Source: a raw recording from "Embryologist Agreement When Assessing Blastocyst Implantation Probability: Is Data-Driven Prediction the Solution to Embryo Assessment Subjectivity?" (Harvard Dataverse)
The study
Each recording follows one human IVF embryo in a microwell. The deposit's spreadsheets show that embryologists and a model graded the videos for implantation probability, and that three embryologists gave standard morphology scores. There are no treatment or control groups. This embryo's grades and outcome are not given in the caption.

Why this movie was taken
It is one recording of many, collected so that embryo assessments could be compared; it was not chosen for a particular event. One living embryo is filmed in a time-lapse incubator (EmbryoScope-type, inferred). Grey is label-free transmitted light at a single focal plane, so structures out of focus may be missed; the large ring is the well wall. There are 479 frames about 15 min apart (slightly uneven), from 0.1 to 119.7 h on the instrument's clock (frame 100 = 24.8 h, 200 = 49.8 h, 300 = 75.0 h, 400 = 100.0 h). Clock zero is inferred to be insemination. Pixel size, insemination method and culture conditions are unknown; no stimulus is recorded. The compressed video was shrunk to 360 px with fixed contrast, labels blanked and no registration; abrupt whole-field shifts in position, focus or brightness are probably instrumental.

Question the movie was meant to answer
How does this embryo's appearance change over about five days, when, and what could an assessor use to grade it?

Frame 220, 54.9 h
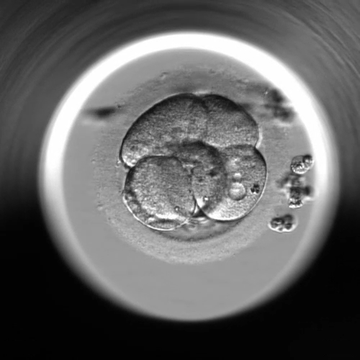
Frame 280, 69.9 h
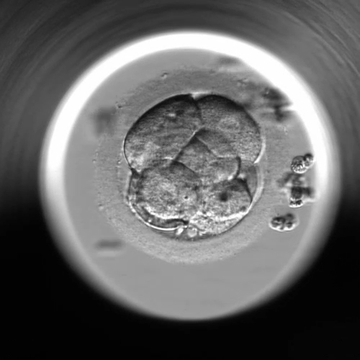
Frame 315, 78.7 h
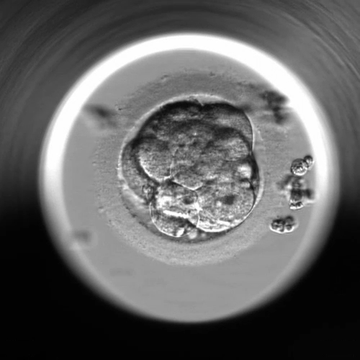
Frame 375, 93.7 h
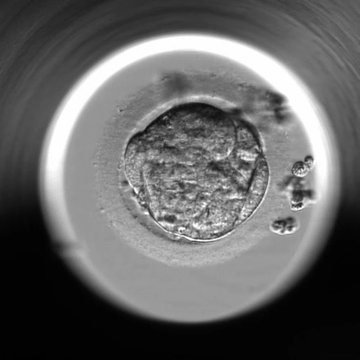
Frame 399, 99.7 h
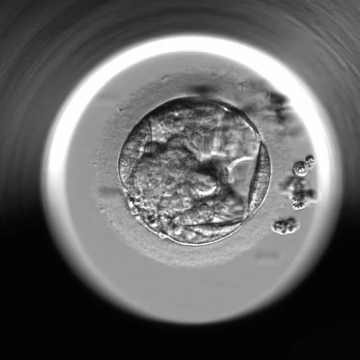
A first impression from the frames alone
A thread spans the cleft between sister blastomeres about 20 h after they formed. Frames: when one upper cell rounds away at 74.2-75.2 h, a fine bright strand and a small bright body lie in the opening cleft. The cleft kept its place from 54.6 to 71.7 h, so the cells are very probably sisters. Established: in mouse preimplantation embryos, sister cells can stay joined by interphase microtubule bridges after division. Inference: the strand could be a persistent cytokinetic bridge exposed by mitotic rounding. A retraction fibre or stretched adhesion would look similar.

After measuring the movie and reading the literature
Thread ties embryo cell to its shell
When one cell of this human embryo rounds up at about 74 hours, a fine thread appears for two or three frames between the cell region and the surrounding shell, so it is most likely a known shell-to-cell thread and not a leftover bridge between sister cells.

The tests that would settle what this strand is (several focal planes, finer time steps, tubulin or midbody staining) cannot be run on this recording. What follows is geometry from one thread in one of four embryos, measured in two frames.

A blastomere entering mitosis rounds up and pulls away from what it was touching. At about 74 h the upper-left cell does this and opens a clear gap below the zona pellucida. A fine line with a bright bead lies in that gap in frames 296-298. It is real: the line is 34.5 grey levels deep in 297 and 15.3 in 298, while the same search in 21 and 19 control columns of the same gaps gives at most 3.1 and 2.1. Shrinking and compression blur it but are unlikely to draw one line in two consecutive frames. There is no averaging or projection. The single focal plane can hide its true depth and its end.

It does not join the sisters. It runs from near the zona to the edge of the rounding cell beside the cleft. Between the two frames the fitted upper end shows no measurable shift (188.63±0.21 to 188.70±0.33), while the lower end moves about 2 px. By 299 only a bead near the zona is resolved. The cells themselves are very probably sisters.

Some evidence is less tidy. The bead is halfway along the thread in 297 and near the zona only from 299, so it is not a fixed anchor, and it sits about 2 px from the line's extrapolated end. Frame 296 seems to have two filaments, by eye only. A bead at nearly the same place during the 53.9-54.4 h division hints at an older attachment, but the border carries 4-7 bright spots per frame, and none was seen there in sampled frames 1-160. A midbody remnant caught on the zona, or a drawn-out fragment, is not excluded.

The best reading is a zona-to-cell tether, either a perivitelline thread or a retraction fibre. Three other embryos showed no clear case in the gaps inspected, one of them barely testable; this says nothing about frequency.

The structure is known. The nearest paper opened, a review, defines perivitelline threads in these terms and cites a study finding them in 77% of 525 human embryos; that study was not opened. The dataset record does not mention them, and the source paper was not found. Nothing new is established here.

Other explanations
1) Persistent cytokinetic bridge between sisters: about 5%. For: the cells are sisters; a mid-thread bead in 297 could suggest a midbody. Against: the strand heads to the zona and not to the other cell; possibly two filaments in 296. A midbody remnant later caught on the zona is not excluded. The deciding tests (tubulin or midbody stain, several focal planes) cannot be run here.
2) Within the tether reading, a new retraction fibre and an older perivitelline thread are not separable; I give the older thread only slightly better odds. The earlier bead at a similar place favours it weakly, given 4-7 border spots per frame.
3) Fragment or debris drawn out in the gap: about 11%. For: a bead that changes position between 297 and 299, and a globule about 10 px wide near this site in 326-346. Against: a straight continuous line over 16-17 rows. A fragment on a thread would fit both.
4) Optical edge, compression or focus artefact: about 4%. Against: 34.5 and 15.3 against control maxima of 3.1 and 2.1, in two consecutive frames.

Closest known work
Nearest opened: PMC8836137, a review of human embryo fragmentation. It defines perivitelline threads as thin filaments crossing the perivitelline space from zona to oolemma or blastomere membrane, and summarises Derrick et al. 2017 (not found in the open collection, not opened): threads in 77% of 525 blastocysts, 98% appearing at the two-cell stage, almost all with fragments, no relation to implantation or ploidy; a suggested corona radiata origin. Same: geometry, human cleavage-stage time-lapse, associated body. Differs: here one thread is resolved only at about 74 h for 2-3 frames as a cell rounds. Left as new: nothing established.
PMC10366360 (opened by keyword): cytoplasmic strings in blastocysts; different structure and stage.
PMC8202234 (abstract only): transzonal projections of follicle cells; the suggested origin only.
Mouse interphase bridges: not found in two searches; a lead from memory, untested.

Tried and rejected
Automatic bead tracking over 212-221 and 290-325 locked on to edges in many frames and was kept only for 216-218 and 299-306, with 308-311 noted. Ridge tracing jumped between features in 296 and 216 and was dropped there. The control-column line test had no wide enough gap in 295, 296 and 300-302, and no control columns in 299. My first noise comparison (residual SD against median depth) mixed filters and is replaced by a check. My earlier statement that the outer end stayed within 0.1 px ignored the fit error and is replaced. A look at other gaps of this movie gave no second clear thread.

